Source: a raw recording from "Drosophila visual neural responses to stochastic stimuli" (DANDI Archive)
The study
The authors alter ion channel expression in single cell types of the fruit fly's motion-detection circuit and ask how the timing of excitatory and inhibitory inputs sets the speed tuning of motion detection. Direction-selective T4 cells (light edges) receive excitation from Mi1 and Tm3 and inhibition from Mi4 and the amacrine cell CT1.

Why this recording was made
It is one of many in a collection comparing visual responses of circuit neurons in control and manipulated flies. Going by its label (Tm3_GC6f_Mi1), this female is a genetic control: Mi1 driver, no manipulation. Two-photon imaging (930 nm) of Tm3 neurons in the optic lobe of a living fly; GCaMP6f brightens as calcium rises. One grey fluorescence panel. The clip covers 0 to 59.69 s: 195 frames, each averaging 4 raw frames, about 0.31 s apart at the stated 13 Hz (a header says 3 Hz, taken to be an error). Averaging hides faster changes. Light smoothing, fixed contrast, 2x enlargement; apparently already motion-corrected, which can leave black margins and jumps. Bleaching is not corrected. Scale and orientation are unknown. Visual stimuli were used in the session, but those shown during this clip are not stored; horizontal stripes or uniform flicker are probably stray stimulus light. The excerpt was not chosen for its content and may be uneventful.

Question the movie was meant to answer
Does the calcium signal of Tm3 neurons change over time in this control fly, and if so where, when and how?

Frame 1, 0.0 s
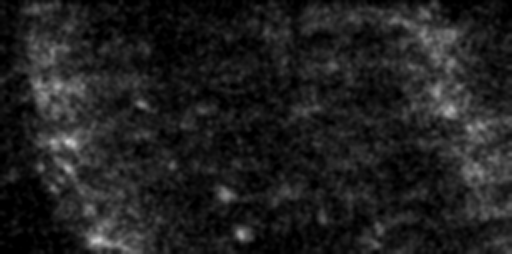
Tm3 neurons carry brightness increments through the fly's optic lobe. From other work, L1 hyperpolarizes to light and releases glutamate onto Tm3, and Tm3's calcium rises at light onset. This sign change depends on the glutamate-gated chloride channel GluClα, but not at the L1-to-Tm3 synapse alone: Tm3 keeps its responses when it loses GluClα by itself, and GABA receptors (Rdl) contribute (PMC6845231). Its arbors lie in medulla layers M1 and M5 and again in M9-M10, where it releases acetylcholine onto T4 dendrites beside Mi1; its axon then continues to the lobula. Because Tm3 and Mi1 excite T4 while Mi4 and CT1 inhibit it, the relative timing of these signals shapes T4's speed tuning. This control animal shows how Tm3 behaves when Mi1 is unmanipulated.

GCaMP6f reports calcium, which rises as depolarization opens voltage-gated channels. Here the Tm3 processes form two patchy bands with a dim zone between them, probably arbors in two neuropil layers joined by thin neurites, although without a known orientation I cannot name the layers. Compact bright spots along one band and in the gap are probably varicosities or neurites cut in cross-section; cell bodies are unlikely there, since Tm3 somata lie outside the neuropil. Most of the tissue is faint, compatible with low resting calcium, but one frame cannot separate activity from uneven GCaMP expression or arbor density, so this serves only as a starting reference.

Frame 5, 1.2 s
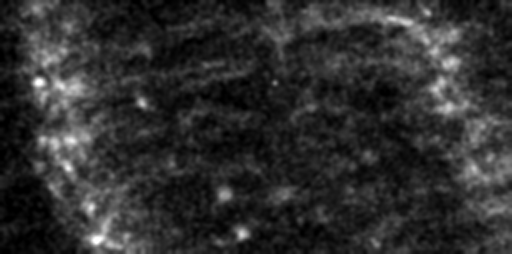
Tm3 arbors in both layers are probably taking up calcium. After a slight dip at 0.3 s, a varicosity-like spot on one layer's outer edge brightens through 0.6, 0.9 and 1.2 s, and neighbouring clusters gain about half of their starting signal. The upper part of the opposite layer gains nearly as much, its lower parts about a third or less, and the neurite arching toward it almost doubles. Sustained depolarization, or repeated brief ones, could open voltage-gated calcium channels throughout the cells and build up the GCaMP6f signal this way. If some of these arbors are release sites, acetylcholine output would probably rise too. The cause could be light or spontaneous activity, since stimulus timing is unknown.

The round spots in the gap rise too, but only by about a quarter, so a uniform gain in brightness does not explain the larger changes. Fine, roughly parallel neurites become visible across the gap at 1.2 s, supporting the idea that columnar Tm3 processes link the layers. Their abrupt appearance could reflect calcium in the neurites or a small focus shift, which might also explain part of the rise. Whether the brightening decays in place will help separate these.

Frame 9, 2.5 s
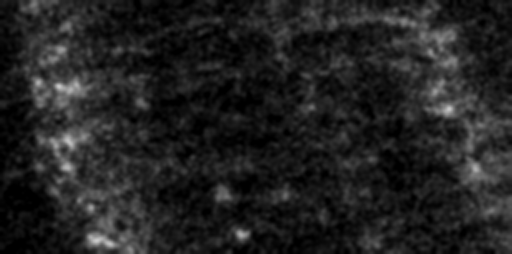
Calcium in the Tm3 arbors is probably falling back after the rise that peaked near 1.2 s. The varicosity on the outer edge of the first layer loses most of its excess signal by 1.5-1.8 s and is near its starting level by 2.5 s without leaving its place. Neighbouring clusters decline more slowly. The upper part of the opposite layer holds most of its gain to 2.2 s, then drops back to its starting level by 2.5 s. Such a decay would follow if depolarization ended, voltage-gated channels closed, and pumps and exchangers cleared calcium; a few hundred milliseconds is compatible with GCaMP6f kinetics. Acetylcholine release onto T4 would then probably fall too.

A focus change remains a serious alternative. The neurites crossing the gap blur by 1.5 s and partly reappear at 2.2 s while the clusters keep dimming, so their visibility probably depends on focus as well as calcium. The two lower round spots also lose about a fifth, returning to their starting level, and the spot nearest the first layer fades by about a third. None of them is therefore a fixed reference, though their smaller changes still argue against uniform gain.

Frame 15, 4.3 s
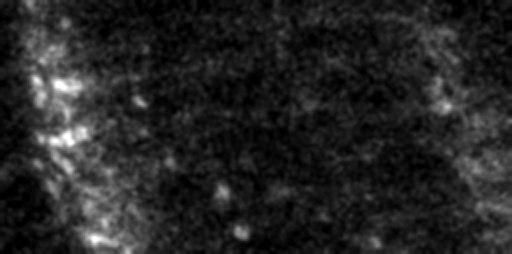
Tm3 arbors in one layer are probably taking up calcium again, apparently the layer that rose near 1.2 s. They keep dimming until 3.1 s and change little at 3.4 s. Its clusters then brighten steadily from 3.7 to 4.3 s, most strongly in two separate bars that run across the layer, roughly along the direction of the linking neurites. These may be terminals of single Tm3 cells or columns. A build-up over nearly a second suggests sustained or repeated depolarization admitting calcium faster than pumps remove it. If so, acetylcholine release there would probably rise too.

The opposite layer does not follow: its upper part fades by 4.0-4.3 s, as does the neurite arching toward it. Compartments of one cell type can differ in calcium, but a tilt in focus could also sharpen one layer while blurring the other. The two lower round spots hold roughly steady, so overall gain has not risen. The spot beside the brightening layer strengthens from 3.7 s, fitting either explanation. With stimulus timing missing, a second rise does not yet establish a light-driven rhythm.

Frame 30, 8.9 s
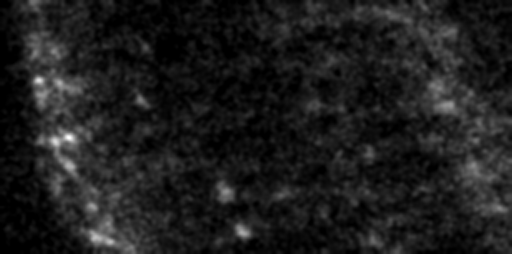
Calcium in the Tm3 arbors has probably fallen again after a rise that peaks at about 4.6 s. The upper bar then loses signal through 4.9 and 5.2 s, while the lower one shrinks toward two varicosities. Both bars are weaker at 5.8 s, and they stay in place, which fits calcium clearance after depolarization ends. Fine arbors around and below the bars, and the bars themselves, partly recover at 6.8 s. The fine arbor then fades through 8.0-8.9 s, while the bars hold a slightly raised level until about 8.6 s. This may be a smaller calcium entry, perhaps with a brief return of acetylcholine release. The varicosities outlast the surrounding arbor, possibly because they hold more indicator or more resting calcium.

The opposite layer shows no matching fall; it is already low, having faded as the bars rose, and stays so. The neurite arching toward it is visible again at 8.9 s, so a tilting focus could still exaggerate the difference between layers. The lower round spots fluctuate, so they are only approximate references. Their failure to brighten while the fine arbor recovers at 6.8 s argues against a uniform gain change.

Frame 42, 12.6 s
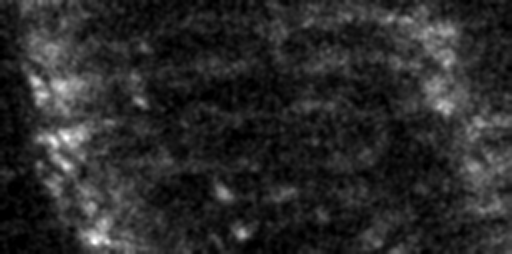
Tm3 arbors in both layers are probably gaining calcium again, starting abruptly at about 10.8 s rather than at 12 s. Until 10.2 s the bars decline to near their starting level. Then the arching neurite nearly doubles from 10.2 to 10.8 s, the upper part of the opposite layer gains more than half, and the bars rise by about two fifths. The bars dip at 11.4 s and brighten again between 12.0 and 12.6 s with the fine arbor around them, while the opposite layer stays raised. Depolarization spreading through Tm3 processes could open calcium channels in both layers; if so, acetylcholine release would probably increase. The joint onset comes about 10 s after the similar one at 0.9-1.2 s, so a repeated drive becomes possible, though two events cannot show it.

Unlike at 4.3 s, the layers now rise together, which a focus tilt favouring one over the other would not readily explain. A common focus shift still could: neurites crossing the gap stand out at 10.8 s, fade by 11.4 s and are visible again at 12.6 s. The lower round spots do not brighten clearly, arguing against a uniform gain change. Whether this rise decays in place is still unknown.

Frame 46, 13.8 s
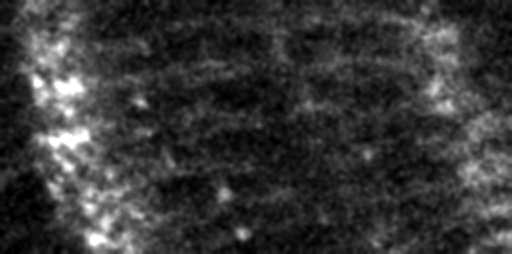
Calcium probably surges through the Tm3 arbors of the bar layer by 13.8 s, the strongest and broadest rise so far. The 12.6 s increase eases only slightly, with both bars a little weaker by 13.2-13.5 s. The bars then gain about half again within one 0.3 s step, along with the fine arbor and clusters above and below. GCaMP6f can rise this fast if many calcium channels open together. Such synchrony across probable columns suggests shared drive, perhaps light acting on many Tm3 cells, though spontaneous activity remains possible. If these are output sites, acetylcholine release would probably jump too.

The opposite layer gains less: its lower part strengthens from 13.5 s and its upper part, already raised, adds little. The lower round spots rise by about a tenth to a fifth and the spot beside the bar layer by about a third, well below the bars. A gain change alone is therefore unlikely, but these spots are not steady and gap-crossing neurites sharpen too, so focus may add to the surge. It comes a little over 9 s after the previous rise of the bar layer, and the peak spans one frame so far.

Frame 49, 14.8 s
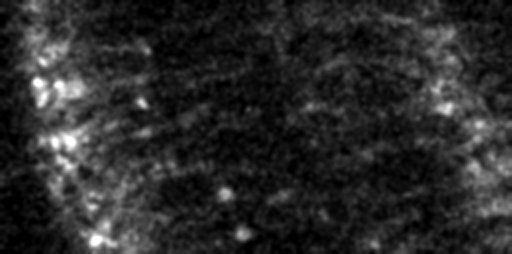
Tm3 arbors in the bar layer are probably clearing the calcium that surged by 13.8 s. The surge was not a single-frame flash: both bars reach their peak at 14.2 s, about twice their level in quiet periods, then dim in place through 14.5 and 14.8 s. The side of each bar facing the gap loses most, leaving the lower bar as two varicosities again, and the fine arbor around them fades too. A fast rise, brief plateau and slower fall are what GCaMP6f should show if depolarization ends, calcium channels close and pumps remove calcium; acetylcholine release would then probably decline as well. The varicosities again outlast the finer arbor, perhaps through more indicator or slower clearance.

The lower round spots hold their level from 13.8 to 14.8 s. The spot beside the bar layer peaks with the bars at 14.2 s and is back to its 13.8 s level by 14.8 s, while nearby neurites stay distinct. Neither falling gain nor simple defocus therefore readily explains the decay, though a small plane shift could contribute. The opposite layer also dims, mainly in its upper part, which loses about a quarter.

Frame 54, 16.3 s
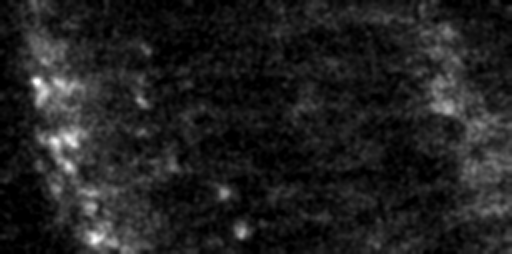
Tm3 arbors in the bar layer are probably settling back toward resting calcium after the 13.8 s surge, with no new rise of comparable size. The gap-facing part of the upper bar fades by 15.4 s and recovers only slightly afterwards, while the two varicosities of the lower bar persist until 16.0 s and weaken at 16.3 s. Continued calcium removal by pumps and exchangers would fit, and would probably keep acetylcholine release below its level during the surge. The outer-edge varicosity of the upper bar remains bright throughout, again pointing to more indicator or higher resting calcium there.

Not all of this loss can be counted as calcium clearance. At 15.1 s the gap-crossing neurites blur abruptly, the spot beside the bar layer weakens, and the opposite layer's distinct puncta merge into a diffuse band; some detail returns at 15.7 s, then fades. Such simultaneous loss of detail suggests focus or residual motion, so the opposite layer's calcium change is uncertain.

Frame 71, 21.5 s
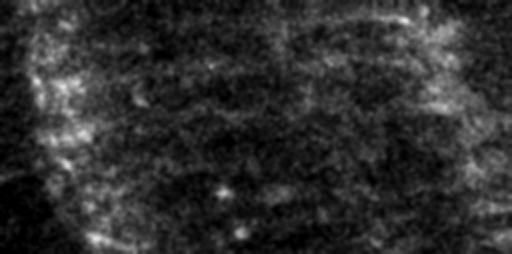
Tm3 arbors in the bar layer probably keep some raised calcium until 17.5 s, reach resting level by about 18.2 s, and take up calcium again from about 20.3-20.9 s. The bars hold roughly a third above their quiet level through 17.2-17.5 s, then step down at 17.8 s and stay weak while the lower bar's varicosities persist, consistent with depolarization ending late. The arching neurite and the upper part of the opposite layer strengthen first, at 20.3 s. The bars follow at 20.9 s, and by 21.5 s both extend toward the gap with brighter fine arbor. Renewed depolarization could open calcium channels in both layers and would probably raise acetylcholine release. This joint onset again follows the previous one, at 10.8 s, by about 10 s.

Focus may account for part of this. The lower bar's varicosities lose contrast as its gap-facing end gains, and a thin process appears beyond the bar layer's outer edge. The lower round spots brighten briefly at 20.6-21.2 s, one of them by nearly two fifths, then fall back by 21.5 s while both layers stay raised. Uniform gain therefore does not explain the rise. At 17.2 s, oblique strands below the bars brighten as the lowest round spot weakens, more likely a brief plane shift.

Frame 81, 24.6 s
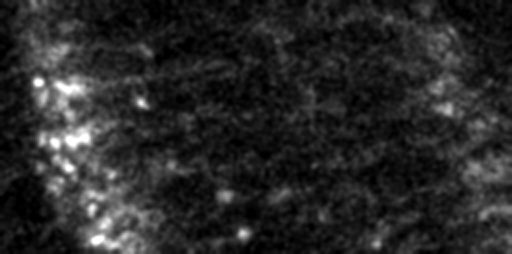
Calcium probably surges again through the Tm3 arbors of the bar layer by 24.6 s, resembling the 14 s event but somewhat weaker. After the joint rise at 21.5 s the bars fall back within 0.3 s and stay low from 22.2 to 23.7 s apart from a one-frame gain at 22.8 s. Both then brighten by nearly half within about 0.6 s, together with varicosities along the layer below them. Near-synchronous calcium entry across several probable columns again suggests shared depolarization, perhaps driven by light, and would probably raise acetylcholine release if these are output sites.

The opposite layer moves the other way: its upper part stays raised until 23.7 s, then drops by about a third, with the arching neurite, just as the bars begin to brighten. The same exchange occurred near 4 s. The layers may differ in timing, or a tilting plane may bring one layer in as the other leaves; the sharper puncta and brighter spot beside the bar layer keep that possible. The lower round spots show no gain, so overall brightness has not increased. The last three bar-layer rises, near 4.6, 14.2 and 24.6 s, are each about 10 s apart, which begins to suggest a repeating drive.

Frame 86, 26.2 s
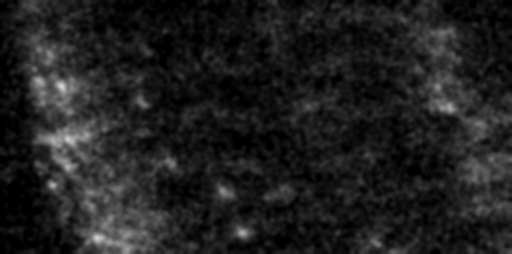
Tm3 arbors in the bar layer are probably clearing the calcium that surged by 24.6 s. Both bars stay strong at 24.9 s, then dim in place through 25.2 and 25.5 s, as do the clusters below them, repeating the brief plateau and slower fall of the 13.8 s event. Calcium channels closing as depolarization ends, with pumps and exchangers outpacing entry, would explain this; acetylcholine release onto T4 would probably fall too. The lower bar's puncta are distinct again at 25.8 s yet still much weaker than at the peak, so defocus alone is a poor explanation.

By 26.2 s, however, the puncta smear and the upper bar's outer-edge varicosity fades into diffuse signal, so the last step probably includes a plane shift or motion. That varicosity's fading also weakens my idea that it simply holds more indicator or resting calcium. The lower round spots dim only slightly and the opposite layer shows no matching decay, again placing the main calcium change in one layer.

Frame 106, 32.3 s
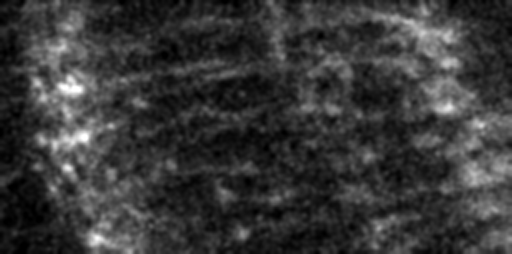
Tm3 arbors stay near resting calcium until 29.5 s, and the stronger signal from 30.2 to 32.3 s probably mixes calcium entry with a different plane through the cells. The opposite layer begins to strengthen at 29.8 s and the arching neurite doubles by 30.2 s, while the bars gain more modestly, peak at 31.1 s and ease back. By 32.3 s both layers are much brighter, as depolarization opening calcium channels throughout the cells would allow, and acetylcholine release would then probably rise. Joint onsets at 0.9, 10.8, 20.3 and 29.8-30.2 s now form a series spaced by about 10 s, so a repeated drive is likely, whether it acts on the neurons or also on the brain's position.

A plane shift is clearly involved at 32.3 s. The upper bar is brightest in its gap-facing part while its outer-edge varicosity gains little. Many parallel neurites cross the gap, and a ring of label with a dark centre appears near the opposite layer, possibly processes around an unlabelled structure such as a trachea. The lower round spots lose contrast, arguing against a uniform gain increase. I therefore cannot size the calcium change here.

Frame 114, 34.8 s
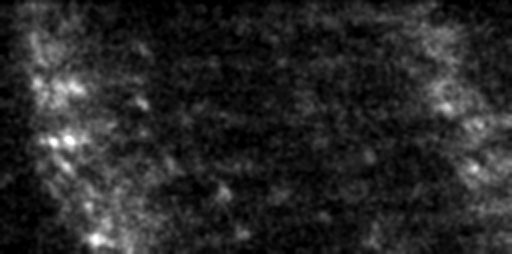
Tm3 arbors in the bar layer probably surge again at 34.2 s, within a recovery from the plane displacement seen at 32.3 s. From 32.3 to 33.8 s parallel neurites cross the gap and both layers stay bright, although the ring loses its clear outline. Then the bars gain a further fifth within 0.3 s at 34.2 s, becoming as bright as at 24.6 s, and the fine arbor and the spot beside the layer brighten too. Both bars dim in place by 34.8 s, as expected if depolarization briefly admits calcium that pumps then remove; acetylcholine release would probably follow. This comes about 10 s after the 24.6 s surge.

The upper opposite layer moves the other way, losing about two fifths between 33.8 and 34.8 s with the crossing neurites and arching process. Meanwhile the varicosities of the lower bar and the spot beside the layer become distinct again. Calcium clearance alone would not restore those landmarks, so the tissue is also returning to its earlier plane, and the size of the surge is uncertain. The lower round spots show no matching gain, arguing against a uniform change. Cell-wide calcium entry at 32.3 s remains possible but unproven.

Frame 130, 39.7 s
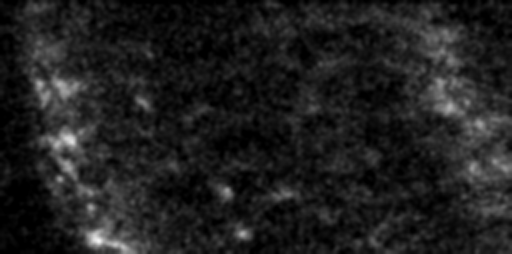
Tm3 arbors in the bar layer probably drift down toward resting calcium over these five seconds, with no surge like those at 13.8 and 24.6 s. The fine arbor around and below the lower bar stays fairly bright to 36.3 s, weakens at 37.2 s, returns briefly at 38.8 s, then is at its faintest by 39.7 s, leaving mainly varicosities. The lower round spots remain distinct at 39.7 s, so a uniform gain loss or simple defocus does not readily explain this. Pumps and exchangers outpacing calcium entry would, and acetylcholine release would then probably be low.

The 38.8 s return is weaker evidence for activity: gap-crossing neurites, the spot beside the bar layer and the round spots all sharpen with it, suggesting a plane shift. A shift back could also account for part of the final fading, since the lower bar's varicosities and the one below it change shape. The opposite layer keeps its patchy pattern with little net change.

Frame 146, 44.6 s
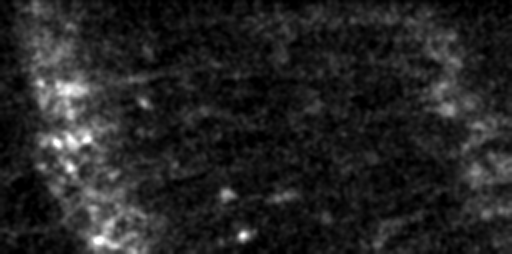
Calcium probably surges again through the Tm3 arbors of the bar layer by 44.6 s, resembling the events near 4.6, 14.2, 24.6 and 34.2 s. Earlier, between about 40.0 and 42.2 s, the upper opposite layer and the arching neurite strengthen modestly, a weaker version of the joint rises seen about every 10 s before. The bars gain briefly at 40.6-40.9 s, partly with a brighter round spot and so perhaps a plane shift, then fall to their low level through 44.0 s. From there they brighten by about half within 0.6 s, together with the varicosity below them and the fine arbor farther along the layer. Shared depolarization opening calcium channels across several probable columns would explain this, and would probably raise acetylcholine release.

The opposite layer does not rise with the bars; it has already drifted back down. Focus contributes: the lower bar resolves into three varicosities, the spot beside the layer reappears, the lowest round spot sharpens and a neurite leaving the upper bar becomes visible. Broad gain in the fine arbor makes sharpening alone less likely, but decay in place is still needed. Five bar-layer rises spaced by about 10 s make a repeating drive likely; whether it is light remains unknown.

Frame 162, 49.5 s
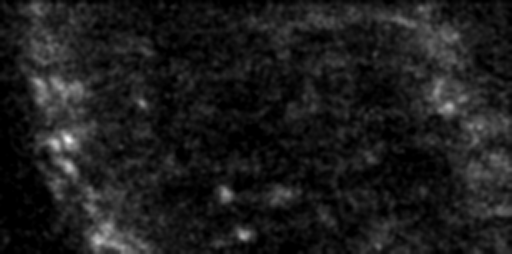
Tm3 arbors in the bar layer are probably clearing the calcium of a surge that peaks at 44.9 s, but more slowly than after the surges near 14 and 24.6 s. The bars take about 2.5 s to lose half of their excess signal, against about 1 s after those two. The gap-facing varicosity of the lower bar loses its distinct signal by 46.2 s, and the upper bar stays fairly strong until then, weakening by 47.1-48.0 s. The lower bar's other two varicosities outlast it, dimming clearly only by 49.5 s. GCaMP6f alone should decay within about a second, so calcium entry probably continued or recurred before pumps and exchangers prevailed. Acetylcholine release would then probably decline gradually.

Fine arbor farther along the layer brightens again at 47.1 s, then fades. This could be a small local calcium entry, but the spot beside the layer weakens simultaneously, so a plane shift is also possible. The lower round spots remain distinct at 49.5 s, arguing against uniform gain loss, although smearing of the upper bar suggests motion contributes to the last step. The opposite layer stays low throughout, with no matching decay.

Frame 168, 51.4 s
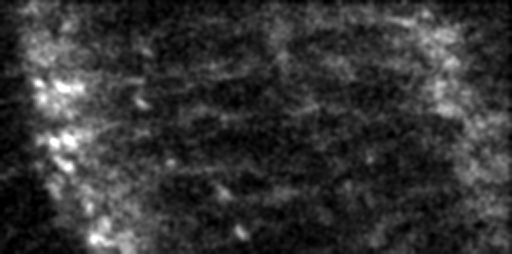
Calcium probably rises again through Tm3 arbors in both layers by 51.4 s, as strongly in the bars as at 24.6 s but less than at 14.2 s. The bars stay weak through 50.2 s. The upper opposite layer and the arching neurite begin to strengthen at 50.2-50.5 s, when the bars also gain briefly and gap-crossing neurites become crisp; the bars' gain has largely gone by 50.8 s. By 51.4 s both bars, the varicosity below them and the surrounding fine arbor brighten together, and the upper opposite layer has doubled since 49.5 s. Shared depolarization opening calcium channels throughout the cells could explain this, and would probably raise acetylcholine release.

Because both layers take part, this is not another bar-layer surge like that of 44.9 s. It repeats the joint rises that began near 0.9, 10.8, 20.3 and 30 s, with a weaker one near 40 s, and so continues the roughly 10 s rhythm. Neurites again cross the gap and the lower round spots elongate, so motion contributes. Those spots do not gain enough brightness for a uniform gain to explain the rise. Decay in place is still needed.

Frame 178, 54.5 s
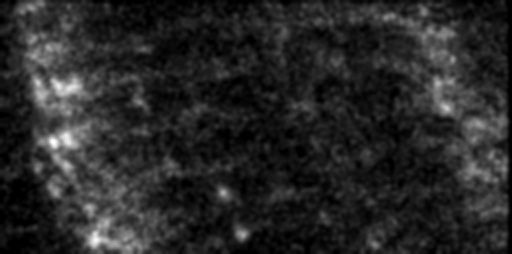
Tm3 arbors in both layers probably hold raised calcium after the 51.4 s rise, fluctuating rather than clearing it. Both bars and the varicosity below them dim at 51.7 s, strengthen again to their 51.4 s level at 52.9 s, and recover once more at 53.8 s. Even at 54.5 s the bars remain well above their level at 50.2 s, although the lower one is reduced mainly to two varicosities. Repeated or sustained depolarization, with calcium entering almost as fast as pumps and exchangers remove it, would explain this; acetylcholine release would probably stay raised.

The upper opposite layer also stays high, peaking at 52.9 s, until about 54.2 s, then falls by about a fifth at 54.5 s with the arching neurite. Some of the fluctuation is probably movement: gap-crossing neurites and fine strands below the bars become crisp at 52.9 s, and the lower bar resolves into a row of puncta. A plateau of about 3 s in both layers is harder to explain by brief displacement, though a sustained one could mimic it, as around 32.3 s. The lower round spots change little on average and are compact at 54.5 s, arguing against uniform gain or simple defocus.

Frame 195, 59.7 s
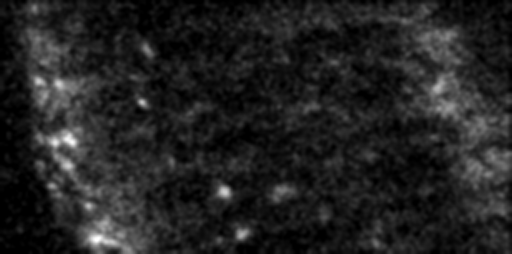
Tm3 arbors in the bar layer probably surge once more at 54.8-55.1 s, about as strongly as at 24.6 s and about 10 s after the 44.9 s surge, as the upper opposite layer fades. The bars dip by 56.0 s, recover at 56.6 s and fall to near resting level by 57.8 s; the fine arbor below stays bright to 57.2 s before fading. Prolonged or repeated calcium entry, later outpaced by clearance, could explain this; acetylcholine release would probably follow. Gap-crossing neurites are visible at 55.4 s, so focus may contribute.

Both the bars and the fine arbor brighten briefly at 59.1 s, with the middle of the opposite layer and the round spots, which suggests a plane shift at least in part. By 59.7 s they have dimmed again, but remain above their level at 0 s. A broader round spot, glimpsed earlier, becomes clear again, suggesting a plane change.

Across the clip, Tm3 calcium probably does change, with a period of about 10 s. Each cycle opens with a rise in both layers, weak near 40 s; the bar layer then peaks, near 4.6, 14.2, 24.6, 34.2, 44.9 and 55.1 s. Three other control flies of this collection also cycle at about 10 s, so a repeated stimulus is the likeliest cause, though its record is missing and rhythmic brain movement may contribute.

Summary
Tm3 neurons relay brightness increments toward T4. From other work, L1's glutamate signal is inverted with help from GluClα and GABA receptors, so Tm3 calcium rises at light onset (PMC6845231), and Tm3 terminals release acetylcholine onto T4 beside Mi1. Here Tm3 arbors occupy two neuropil layers joined by fine neurites. The GCaMP6f signal cycles with a period of about 10 s. Each cycle opens with both layers gaining signal, at about 0.9, 10.8, 20.3, 30 and 50.5 s, with a weak version near 40 s. The bar layer, whose clusters may be single columns, peaks near 4.6, 14.2, 24.6, 34.2, 44.9 and 55.1 s. The 14.2 s peak is strongest, about twice the quiet level. Most peaks build within about a second and lose half of their excess in about 1-1.5 s, as expected if depolarization admits calcium and pumps and exchangers then remove it; after 44.9 s this takes about 2.5 s. From 51.4 to 54 s the signal stays raised. Acetylcholine release was not measured; it probably follows calcium. Brain movement shifted the plane repeatedly, most strongly from 32.3 to 33.8 s. At 59.7 s the bar layer has dimmed but is still about a fifth to a third brighter than at 0 s.

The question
The movie answers where and when fairly well. Tm3 calcium probably changes rhythmically, most clearly in the bar layer. The cleanest surge is 24.6 s: both bars, their varicosities and the fine arbor are far brighter than in quiet periods, while the lower round spots show no comparable gain. Across the clip those spots carry almost no 10 s rhythm, so changing gain cannot explain it. The period holds when any single cycle is left out. Three other control flies in this collection also cycle at about 10 s, and a fly with slowpoke overexpression switches between about 5 s high and 5 s low. Repeated visual stimulation is therefore the likeliest cause; 5 s full-field flashes raise Tm3 calcium in other work (PMC6845231). The stimulus record is missing, so this remains an inference, and movement locked to the same cycle could add to the signal. One control fly cannot show how Mi1 manipulation affects Tm3.

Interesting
1. The layers differ in timing: on average the bar layer peaks about 2 s after the upper opposite layer, and near 4, 24 and 34 s it brightens as that layer dims. In the other control flies the layers cycle nearly together. Tm3 arbors might receive different local inputs, but a tilting plane could produce the same exchange. Confidence in the lag is moderate to high, in a neural cause low. Volumetric imaging with a calcium-insensitive red marker would test it.

2. Several probable columns surge together at intervals of about 10 s. This could be a full-field light cycle driving many Tm3 cells, modified by behavioural state, since peak size and decay vary between cycles. Confidence in the period is high, in light as its cause moderate. Aligning the recording to logged flashes, with a dark control and movement tracking, would separate these.

3. Certain varicosities remain bright when the finer arbor fades, as at 39.7 s. They may have higher resting calcium, slower clearance or simply more indicator. Confidence in their persistence is high, in any calcium difference low. Ratiometric or lifetime calcium imaging with a presynaptic marker would distinguish these and show whether they are release sites.

